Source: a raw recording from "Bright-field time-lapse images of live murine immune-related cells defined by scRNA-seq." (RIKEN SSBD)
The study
The depositors filmed single live mouse cells without labels, then isolated each with an automated cell picker and profiled it by single-cell RNA sequencing, which assigned its type. One set covers three cell lines (T cell, leukemia, hematopoietic progenitor), the other primary blood CD4+ T, CD8+ T and B cells.

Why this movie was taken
It is one of many in a collection pairing live-cell appearance with sequencing-defined type; it was not chosen for a particular event and may be uneventful. The cell was assigned to the T cell line; the three lines were apparently imaged as a mixture (inferred from the file name). No treatment, stimulus or control is recorded; medium, temperature and substrate are unknown. Single panel, greyscale transmitted light, Nikon Ti2-E, 20x objective, one focal plane. Brightness is optical contrast and depends on focus; there is no reporter. 30 frames, 1 min apart, 0 to 29 min, none dropped or averaged. The field is 32 x 32 µm, enlarged 4x (bicubic) to 0.08 µm per pixel, so real detail is limited to 0.32 µm pixels; contrast is fixed. The crop appears re-centred on the cell in each frame (inferred), so travel cannot be measured.

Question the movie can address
What do the cell's outline, size, internal texture and optical contrast look like over 29 min, and do they change?

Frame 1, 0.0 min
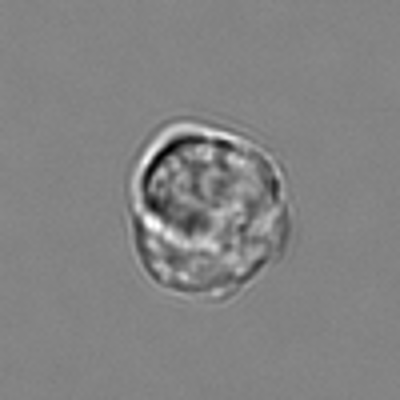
The cell is a single living mouse T-line cell, rounded up and apparently intact, about 12 by 14 µm. That is larger than a resting blood T cell, as expected for a cycling lymphoid line. In T cells generally, a large nucleus fills most of the volume, the remaining cytoplasm holds mitochondria, vesicles and the centrosome, and a thin actomyosin cortex under the membrane sets the shape. Cortical tension keeps an unpolarised cell round, while local actin growth or cortical weakening pushes out ruffles, a leading edge or blebs.

This cell is already asymmetric. A large dome, bounded on its free side by the cell's own refractile edge, meets a fainter granular crescent along a sharp border. Because the dome includes the outer margin and takes up most of the cell, it is a whole region of the cell body, which may contain the nucleus, rather than a nucleus seen in outline. The crescent is probably cytoplasm with organelles in a flatter lobe or at another height. The outline is slightly indented where the border reaches the surface, so a second, overlapping cell could also explain the two parts. The coarse mottling may be chromatin and organelles, but without labels neither can be assigned. The continuous edge and textured interior argue against lysis, and no long protrusion or cleavage furrow is evident.

With no recorded stimulus, the movie tests how stable this shape and internal arrangement are over 29 min: whether the cortex remodels, the contents shift, or the cell deteriorates.

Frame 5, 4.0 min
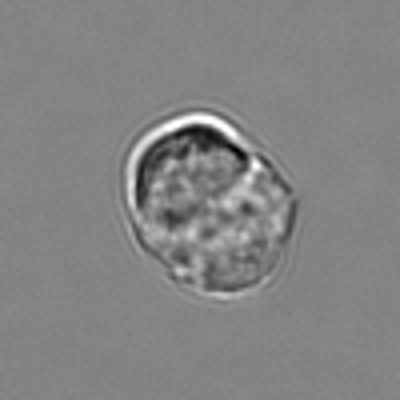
The cell is actively reshaping its surface, probably as cortical actomyosin tension shifts between a refractile cell body and a fainter, granular lobe opposite it. Within a minute the dark-edged part of the dome narrows to a cap at one pole. By 3 min it is peaked, with a cleft at its shoulder and a paler strip between the outer rim and a dark inner arc. By 4 min the cap is broader and rounder, the cleft is shallower, and smaller kinks mark the opposite side, so the remodelling is not confined to one pole.

The paler strip could be membrane lifted off an older cortex, but the rest of the change does not look like ordinary blebbing. Blebs in Arp3-depleted cytotoxic T cells are about 3 µm wide and rise and retract within a minute, and control cells showed none (PMC7028084). Here the cap is 7 µm or more across and lasts for minutes. A broad, blunt protrusion or two parts of the cell lying at different heights fits better.

The refractile border fades on one flank and re-forms on the other within about two minutes. Rolling of a loose cell could contribute, and an overlapping cell is not excluded. The edge stays continuous and the interior textured, so the cell shows no sign of lysis, but reshaping alone cannot distinguish motility from stress.

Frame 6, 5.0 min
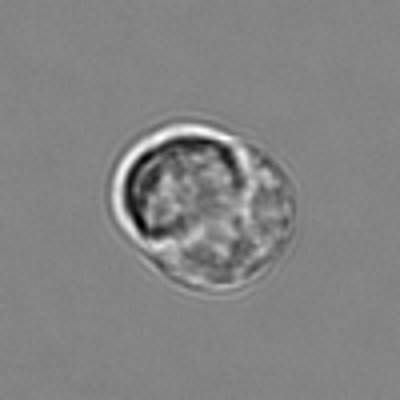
The refractile body, now a broad dome about 10 µm across, separates more clearly from a fainter granular crescent wrapped around its base. Over this minute its dark edge extends, the refractile border curls inward at both flanks, and the kinks on the opposite side flatten. Cortical tension has probably rounded the body and smoothed the lobe around it. The projected area hardly changes and the outline becomes slightly shorter along its former long axis, so the cell is redistributing its contents rather than swelling.

The dome takes up most of the cell, so it is better read as the cell body than as a bleb pushed out from it. The refractile side also shifts by about 20° around the cell, too little to show whether tension is moving around the cortex or the cell is turning.

The dome-and-crescent layout resembles the one at 0 min, which suggests an arrangement that is blurred and re-formed rather than lost. A rolling cell that brings a fixed lobe back into view would look similar, and the inward-curling border could also be one surface overlapping another, so the second-cell explanation stays open. The outer edge remains continuous, with no sign of lysis.

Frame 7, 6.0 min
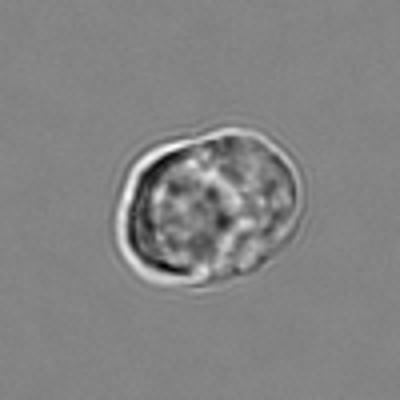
The cell swings its whole asymmetric layout around: the refractile side moves by about 30°, and the long axis of the outline turns the same way by roughly 50°. That paired shift fits a turn of the cell in plane at least as well as a weak patch of cortex travelling around it, although the shape also changes. The border that cut across the cell at 5 min softens into a pale inner arc, leaving a shallow notch where the dome met the body. Beyond the notch, the formerly faint crescent rounds out into a second, granular lobe with a clear rim. This fits contractile cortex holding the notch while cytoplasm shifts between the two sides, since overall size changes little. A tilt that brings the lobe into better focus could also produce it.

Inside the first lobe, a mottled rounded domain about 7 µm across now stands apart from the membrane, separated by a darker strip and edged on its inner side by a pale arc. It may be the nucleus, with dark spots from dense chromatin or nucleoli, but overlying organelles could look similar. The notch is too shallow to indicate division, and the edge remains intact.

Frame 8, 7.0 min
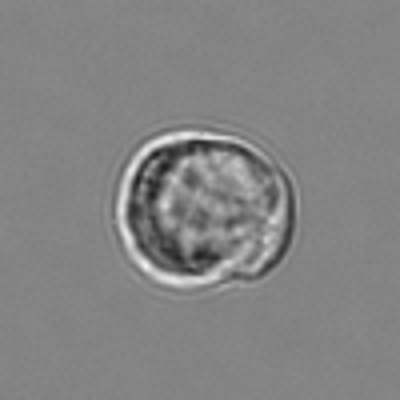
The cell has rounded its two lobes into one large body, leaving a thin crescent on the flank where the granular lobe stood. The earlier notch smooths out within a minute while a sharper cleft appears on the opposite side, at the foot of the crescent. A furrow that opens and closes this fast fits shifting cortical contraction better than division. The outline shortens only slightly, so cytoplasm has probably flowed from the lobe into the main body, although rolling could hide the lobe above or below the focal plane.

Opposite the crescent, the strip beneath the membrane is broader and now visibly granular, as if cytoplasm and small organelles were filling the space behind an expanded surface. The mottled interior now reaches almost to the crescent and its pale inner arc is gone, so the 7 µm domain I called a possible nucleus was not a reliable nuclear outline. The single dominant body makes two cells less likely, without excluding overlap. The edge remains intact.

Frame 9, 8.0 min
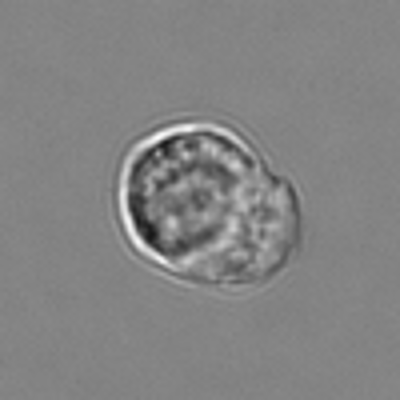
The cell is pushing cytoplasm back into the flank where only a thin crescent remained at 7 min, and the crescent opens into a broad lobe within one minute. The lobe is filled with granules, so it holds organelles as well as fluid and is not a freshly detached, clear bleb. Its weak edge contrast suggests a thinner or flatter region, though a tilt out of focus could look the same. The basal cleft smooths out as a notch forms on the lobe's other side. This alternation again fits a shifting contractile cortex, and the cell lengthens by about 1 µm.

The refractile side, which had swung steadily one way from 4 to 7 min, now swings back by roughly 25°, and the granular strip moves partway around the body with it. A reversal like this argues against a loose cell simply rolling on in one direction, but a back-and-forth turn and cytoplasmic streaming both remain possible.

A rounded domain about 7 µm across stands out again between dark arcs. It may be the nucleus, but the interior has changed too much since 6 min to show that it is the same structure. The edge remains continuous, with no sign of lysis.

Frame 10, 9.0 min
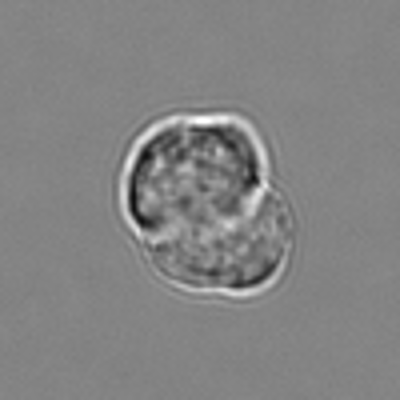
The cell is now constricted between its main body and the granular lobe, probably because contractile cortex tightens around the junction while cytoplasm keeps filling the lobe. The notch on one shoulder sharpens into a cleft with a pale wedge running inward, and a weaker border turns in on the opposite flank. These borders fade before meeting, and mottled contents continue between them across a waist still about 10 µm wide. That favours one cell with a broad connection, though overlapping surfaces could look similar, and it is not convincing evidence of a division furrow.

The lobe now spans the base, and part of its formerly faint outer edge becomes refractile, as expected if a thin region thickens and rounds up; tilt into focus is the alternative. The body's refractile side swings back by a further 45° or so, cancelling the earlier swing, while the lobe stays opposite it. Body and lobe therefore shift together as one persistent layout, close to that at 4-5 min, rather than a new lobe forming elsewhere. The 7 µm domain is again indistinct, so I cannot say that the nucleus stayed in the main body. The intact edge argues against lysis.

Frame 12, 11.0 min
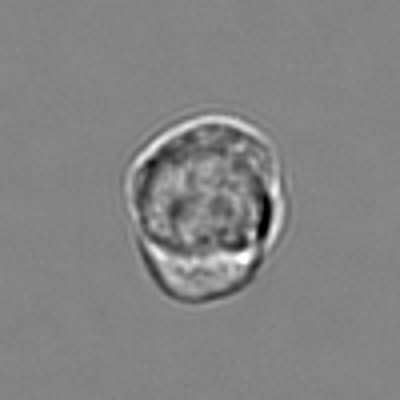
The cell first deepens its constriction and then, between 10 and 11 min, abruptly reorganises into a large mottled body with a paler, smoother cap about 4 µm deep at one end. At 10 min the cleft border runs further inward, yet contents still look continuous at the other side of the waist. A minute later that partial furrow is gone, which argues further against division.

The cap lies at the same end as the lobe and replaces it, so it is probably the remainder of that lobe, narrowed as contracting cortex returned part of its contents to the body. Its edge has switched from bright to dark, so it probably lies at another height. That could make it look pale and smooth without its being empty of organelles. A new bleb is less likely, because the cap is about 8 µm wide and blebs described in T cells are about 3 µm (PMC7028084). Rolling could also expose a different side.

In the body, a rounded domain about 8 by 10 µm is now enclosed by a nearly complete dark boundary and holds two dark patches. It is my best candidate yet for the nucleus with nucleoli, making the earlier 7 µm estimate probably too small. Part of that boundary coincides with the border of the body itself, however, so it may not all be nuclear envelope.

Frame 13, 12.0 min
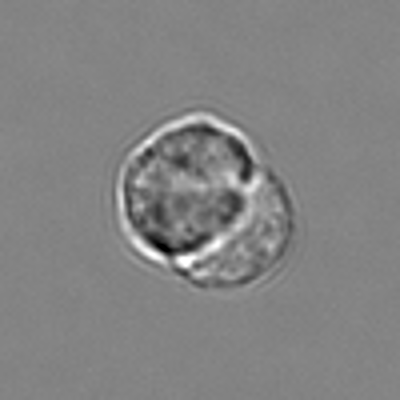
The cell keeps its body-and-lobe form, but the lobe now sits about an eighth of a turn around the body and is filled with granules. Either the yielding stretch of cortex has migrated with cytoplasm following it, or the whole cell has turned. Turning gains some support because the dark arc beside one junction shifts in the same direction as the lobe, though the changed lobe texture and border need some reshaping or tilt as well. The granules show that the lobe carries organelles, so it is not a bleb filled only with fluid, and the pale look at 11 min was probably a matter of its height.

The body has rounded to about 11 by 12 µm, and a refractile border separates it from the lobe. The border breaks near one junction beside a short inward fold, which fits a broad connection but could also be overlap. The 8 by 10 µm outline is lost in mottling that reaches the rim, so the nucleus is again unassigned. The outer edge stays intact.

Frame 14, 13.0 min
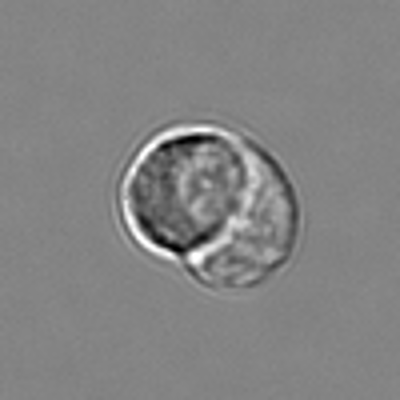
The cell is widening its granular lobe at the expense of the main body, probably because contraction around the body pushes cytoplasm into the more yielding flank. The body shrinks to about 10 by 10.5 µm and loses its peaked top. The lobe thickens and spreads along the flank, smoothing over the junction where the inward fold sat at 12 min, so that fold was a brief crease rather than an advancing furrow. The opposite junction keeps its cleft in nearly the same place, which favours local reshaping over the in-plane turning I considered at 12 min, though tilt out of plane remains possible.

Curved streaks and a small kink near the lobe's free edge suggest folded membrane or ruffling, but displaced organelles could look similar. A paler, rounded domain about 5 by 6 µm now stands out in the body beside the lobe. It could be part of the nucleus, a cluster of organelles or an overlapping surface. The outer edge remains intact.

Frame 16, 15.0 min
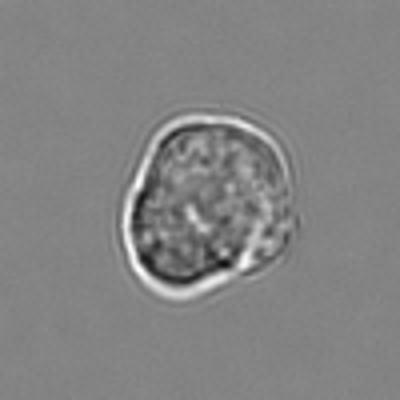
The cell is drawing its side lobe back into the main body while starting to push out on the opposite flank. This fits contractile cortex tightening around the lobe and returning its cytoplasm and organelles through a broad connection. By 14 min the refractile border across the cell has broken up and mottled contents run from body to lobe. By 15 min they fill one body of about 12 by 14 µm, leaving a granular lobe remnant only 2-3 µm deep beside the cleft.

On the far flank, a granular strip opens at 14 min between the membrane and a dark inner arc, and a minute later that side carries a broad, rounded bulge below a shallow bend. The granules in the strip show that organelles are already there, so this is probably cytoplasm displaced toward that side or a blunt protrusion rather than clear membrane freshly lifted off the cortex, though rolling could mimic it.

The merging resembles 5-7 min, and it leaves the projected area about the same, as expected if one cell takes back its own lobe. That further weakens the second-cell idea. The 5-6 µm pale domain blends into the mottling, so it was not a stable nuclear outline. The edge remains intact.

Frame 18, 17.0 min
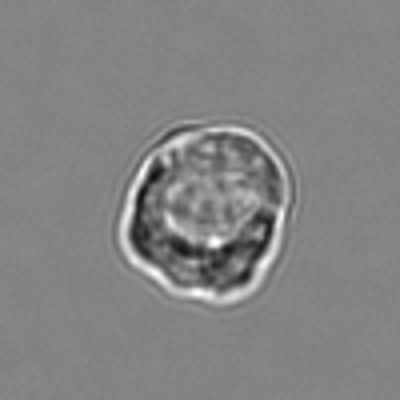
The cell has finished absorbing its side lobe and now gathers dark, granular cytoplasm into a crescent around a paler, rounded interior. Cortical contraction probably drives both steps. By 16 min the lobe is only a thin rim, and the bulge on the far flank has tightened into an angular corner instead of advancing. A minute later that side is broad and scalloped, as if several small stretches of cortex were pulling and yielding independently. Overall size hardly changes, so contents are being redistributed.

The paler domain is about 8 µm wide, with a lower boundary that emerges at 16 min and sharpens by 17 min inside one continuous outline. That makes it a plausible nucleus with organelles packed 3-4 µm deep beside it, though its upper limit is unclear and an overlying fold or cell rolling could look similar. The bright spot at its edge may be a vesicle or lipid droplet. A cap under 1 µm deep on the opposite shoulder could be a new bleb or a tilted edge. The cell's margin remains intact.

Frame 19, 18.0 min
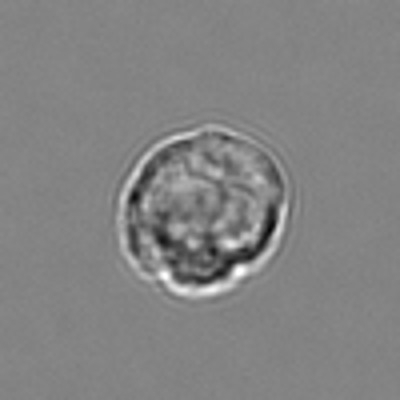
The cell gathers its scalloped flank into one small lobe about 6 µm wide, while the rest of the body rounds up and the long axis shortens by about 1 µm. Cortical contraction has probably concentrated at two points: sharp notches now pinch the lobe on both sides where there were only shallow bends at 17 min. Dark, granular cytoplasm continues from the body into the lobe, so it carries organelles through a broad base and is not a clear, newly detached bleb. The narrow cap on the opposite shoulder is gone, leaving a slight peak nearby, so any bleb there was brief.

The paler domain loses its smooth lower boundary and bright spot, and several smaller bright spots lie near the lobe base, weakening the 17 min nuclear outline. Thin dark curves now cross the interior; they could be folds of the nuclear envelope or of the cell surface. Rolling or a focus shift could contribute, especially where the rim contrast weakens, but the margin remains continuous.

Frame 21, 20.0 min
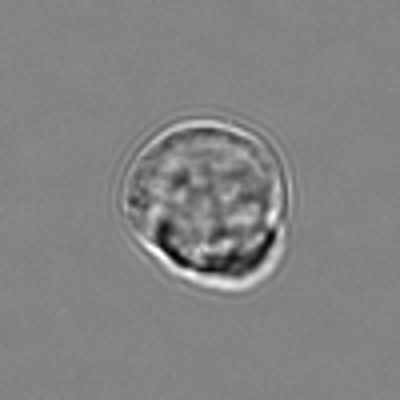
The cell resorbs its small lobe within a minute, then sets up a broader cap on the same side. By 19 min both notches have smoothed and the lobe is reduced to a low bulge beside an obliquely flattened flank. Contraction around the lobe has therefore probably relaxed as its granular contents spread back into the body. A thin granular cap, just over 1 µm deep, stands outside a dark arc on the neighbouring flank. By 20 min that arc is gone and the granules lie under a faint, continuous edge, so the cap was short-lived.

Meanwhile, a sharp cleft opens on the opposite flank, and a heavy dark border curves from it around a cap about 10 µm wide. This fits cortical tension shifting to new points, though tilt could strengthen that border. Mottling continues broadly between body and cap, so the cleft is not a convincing division furrow.

The thin curves I suggested at 18 min might be nuclear folds do not persist, and the nucleus stays unassigned. The margin remains intact.

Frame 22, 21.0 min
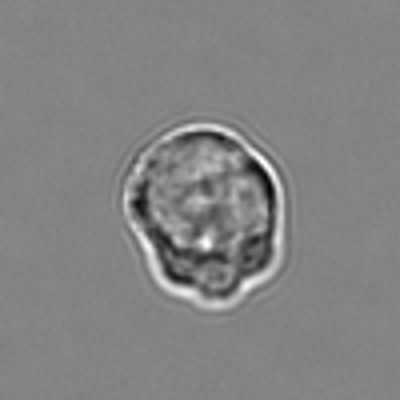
The cell is pushing its cap outward as a lobed pole, while the cleft that flanked it at 20 min closes. That again argues against a division furrow. Cortical tension has probably eased at the cleft and risen along the sides of the pole: the flanks draw in, the cell lengthens by about 1 µm and narrows slightly, and a small bulge, about 3-4 µm wide and 1-1.5 µm high, emerges between two shallow shoulders at the tip. Its mottled contents make it more than a clear, fluid-filled bleb, though a short pseudopod and a bleb already refilled with cytoplasm would look alike here.

Inside, dark curved boundaries now separate a paler, rounded domain about 9-10 µm across from granular cytoplasm packed roughly 4 µm deep at the pole. This layout, with a bright spot at the domain's edge, resembles 17 min and modestly revives the nuclear interpretation. The more even rim suggests that tilt or focus also changed, so rolling may contribute. The margin remains intact.

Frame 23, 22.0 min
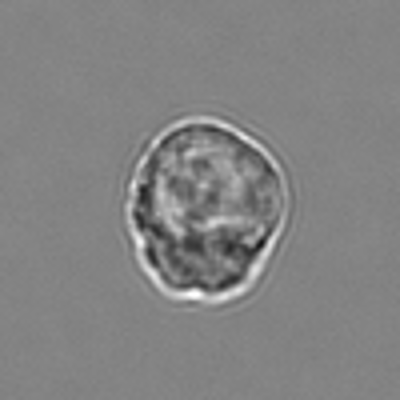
The cell retracts the small bulge at its granular pole within a minute but keeps the polarised layout beneath it. The tip is now blunt, with a shallow dimple in place of the protrusion, and mottled cytoplasm fills the pole to about 5 µm deep. Cortical actomyosin has probably reassembled under the bulge and pulled it in, as happens when blebs retract in other cells, though a short pseudopod could withdraw similarly. Overall length and width barely change, so contents shift locally without obvious swelling or shrinkage.

The paler domain stays on the same side of the granular pole. Its pole-facing boundary is now a pale band instead of a dark curve with a bright spot, and several dark patches lie within it. Persistence over two frames modestly supports a nucleus with dense chromatin or nucleoli, but the clearer outline is now nearer 7-8 µm, so the 9-10 µm estimate is uncertain. The dark band along one flank also fades, so tilt or focus may contribute. The margin remains intact.

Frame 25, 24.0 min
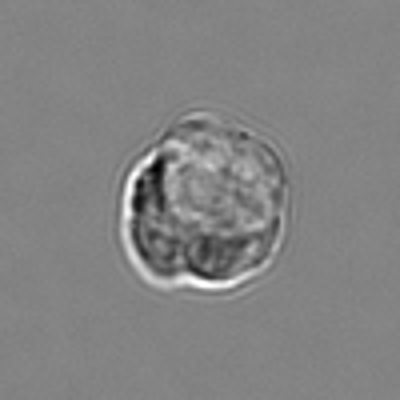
The cell smooths its granular pole and then creases it again, so cortical contraction there is probably coming and going rather than building a lasting furrow. By 23 min the dimple is gone and the pole is broadly rounded, while a shallow shoulder forms on the opposite side. A minute later a notch reopens near the old site. A short pale line runs inward from it between two granular lobes, about 4 and 7 µm wide, and stops at the paler domain. The cell shortens by nearly 1 µm as a faint cap, about 4-5 µm wide and 1 µm high, rises at the far end beyond the shoulder. It could be a shallow bleb, but the rim fades there and strengthens on the opposite flank, so tilt may contribute.

The paler domain, blurred at 23 min, returns about 8-9 µm across, with granular cytoplasm wrapped around two sides. Its recurrence since 21 min strengthens the nuclear reading, though its far limit remains unclear. The margin stays intact.

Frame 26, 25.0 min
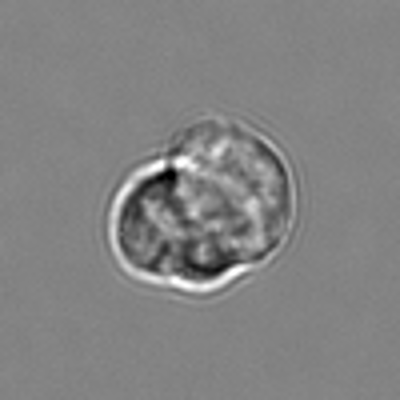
The cell is re-establishing a body-and-lobe shape, probably because cortical contraction now concentrates at the old shoulder while cytoplasm moves into the flank beside it. In one minute the shoulder deepens into a sharp cleft, the dark granular flank swells into a smooth, rounded lobe, and the cell lengthens obliquely by about 1 µm. The crease at the granular pole flattens to a slight kink, which again shows that these indentations are temporary. A new shallow bend lies roughly opposite the cleft, leaving a waist about 11 µm wide. The bright border runs only about 2 µm inward and mottling continues past it, so division is not supported.

The low cap beyond the shoulder is now part of a broad, mottled dome, weakening its reading as a shallow bleb. The dome's fainter rim suggests a different height, so rolling or tilt may contribute. The paler domain breaks into patches and streaks, so its recurrence was weaker nuclear evidence than I implied at 24 min. The margin remains intact.

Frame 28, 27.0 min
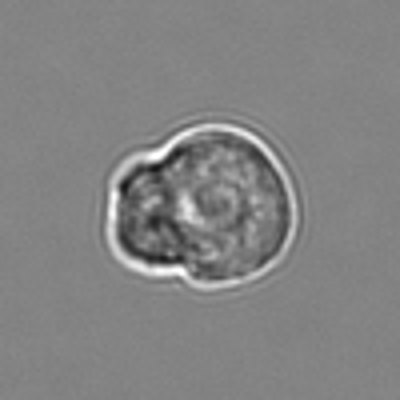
The cell first relaxes its cleft, then gathers the granular flank into a blunt lobe, so cortical contraction has probably released and re-formed around a new base. By 26 min the cleft has opened into an oblique, nearly straight flank and the bend opposite has smoothed, leaving one broad outline. That loss argues again against division. A minute later, indentations on both sides set off a lobe about 9-10 µm wide and 5 µm deep, with a flattened end. Granular cytoplasm still passes through a waist of about 9-10 µm. Overall size barely changes, consistent with contents shifting within one cell.

The dome's faint rim becomes uniformly refractile at 27 min, so tilt, rolling or refocusing probably contributes. The rounded body now contains a finely mottled interior with a ring about 4 µm across and a bright patch beside it. The ring could be a nucleolus in a large nucleus, or a vacuole or overlying fold; no nuclear boundary is clear. The margin remains intact, without signs of lysis.

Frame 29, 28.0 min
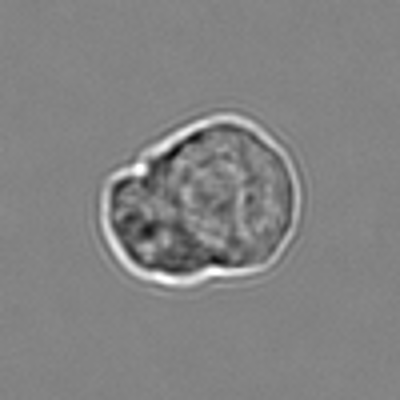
The cell keeps its granular lobe but shifts the lobe's base about 20-30° around the cell. Both indentations move in the same direction, one toward the lobe's tip and the other farther along the body, so the lobe becomes broader and slanted. The dark, granular side of the interior shifts the same way by about 25°, so in-plane turning explains most of this simply. The shape changes too: the cell lengthens by about 0.7 µm, one indentation becomes shallower, and the body goes from a smooth curve to straighter flanks meeting at blunt corners. Cortical tension has therefore probably been redistributed as well. The waist stays about 10 µm wide with mottling continuous across it, again giving no support for division.

A compact, highly refractile spot about 1 µm across now sits in the upper cleft. It could be a tight membrane fold, a tiny bleb or an attached particle.

The bright patch beside the 4 µm ring fades, and pale arcs now outline a less regular domain about 5 µm wide. This weakens the nucleolus reading at 27 min, while leaving an organelle cluster, overlying folds or part of the nucleus possible. The margin remains intact.

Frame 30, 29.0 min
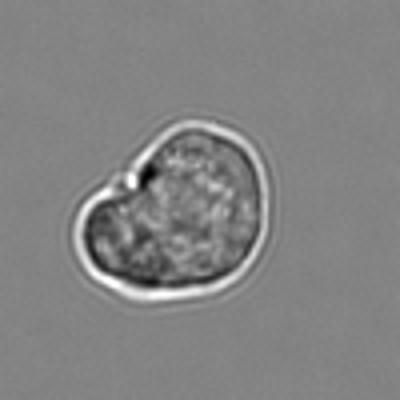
The cell releases the indentation on one side and deepens the cleft on the other, becoming kidney-shaped. Cortical contraction has probably relaxed along the now smoothly convex flank and persisted or tightened at the cleft, while cytoplasm rounds out the lobe's flattened end and the body's blunt corners. Mottling continues across a base about 9 µm wide, and the one-sided furrow again argues against division.

The refractile spot stays in the cleft for a second frame, now with a faint loop about 1 µm across beside it, outside the main margin. That favours a small membrane fold or bleb caught in the crease, although an attached particle remains possible. The pale arcs and 5 µm domain dissolve into even mottling, so they were not a reliable nuclear outline; tilt or focus may contribute.

Over 29 min, the cell formed and took back lobes without division or lysis. Its outline is about a tenth larger over the last three frames, but the rim is also more refractile all round, so growth is not shown. Since 16 min the dark, granular contents have stayed on one side, drifting only slowly around the cell, so an internal front-to-back asymmetry outlasts the changing surface. This fits a dynamic cortex around a loosely kept polarity, with some turning, but cannot separate motility from stress.

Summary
In lymphoid cells generally, contractile actomyosin under the membrane balances internal pressure, and local weakening or actin growth lets cytoplasm bulge outward. This probably explains the single T-line cell here, which reshapes its surface throughout the movie yet keeps a lopsided layout for long stretches. From 0 to about 15 min a refractile body faces a fainter, granular lobe. This layout swings about 70° one way from 4 to 7 min and back by 9 min. The lobe nearly closes at 7 min, is constricted at 9-10 min and is largely reabsorbed by 15-17 min. Smaller lobes and caps then come and go within minutes. From 16 to 29 min, dark granular contents stay on one side of a paler domain, possibly the nucleus, and drift only slowly around the cell. From 25 min clefts set off new lobes on that granular side, leaving a kidney shape at 29 min. Each furrow relaxes or stays incomplete, so none supports division. The margin remains continuous, without signs of lysis. Turning or tilt probably contributes, but the swing back argues against steady rolling. Projected area hardly changes as the early lobe merges, so overlap with a second cell is unlikely, though not excluded.

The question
The movie answers it partly. Outline clearly changes: domed at 0 min, lobed at 8 min, nearly merged at 15 min, blunt-poled at 22 min and kidney-shaped at 29 min. Projected size stays roughly 12-13 by 13.5-16 µm. The cell is most elongated at 6, 9-10 and 28-29 min. Its outline is about a tenth larger in the last three frames, but the rim is stronger then, and volume cannot be measured, so growth is not shown. The interior stays mottled and granular; its details rearrange too much from minute to minute to follow, and no nuclear outline persists reliably. Rim contrast is most lopsided before 15 min, fairly even at 17, 19 and 21 min, uneven again at 24-26 min and strongly refractile all around at 27-29 min. One focal plane cannot separate thickness changes from tilt or focus. One unstimulated cell cannot define its type: of three other T-line cells filmed the same way, one also made granular lobes and two stayed mostly rounded.

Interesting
1. Broad lobes carrying granular contents form and disappear within minutes. They are larger and slower than the blebs described in T cells, about 3 µm wide and over within a minute (PMC7028084), so blunt pseudopods or spreading lobes are the better guess; only the small bulge at 21 min has a bleb's size and brevity. Stress remains possible. I am confident of the reshaping, not its cause. Fast 3D imaging of F-actin and myosin, myosin or ROCK inhibition, and a viability dye would test this.

2. The granular contents keep to one side for the last 13 min while the surface keeps changing. In migrating T cells the centrosome and most microtubules lie behind the nucleus (PMC2808253), so this may be a weak front-to-back polarity; alternatively, the packing of organelles around a large nucleus may simply be slow to change. The persistence is clear, its cause uncertain. Nuclear, centrosome and membrane dyes with z-stacks would distinguish these and exclude a second cell.

3. A refractile spot sits in the cleft at 28-29 min, joined by a faint loop at 29 min. It may be folded membrane, a tiny bleb or an attached particle; confidence is low. Membrane labelling and longer, faster imaging would show whether it is continuous with the cell surface.

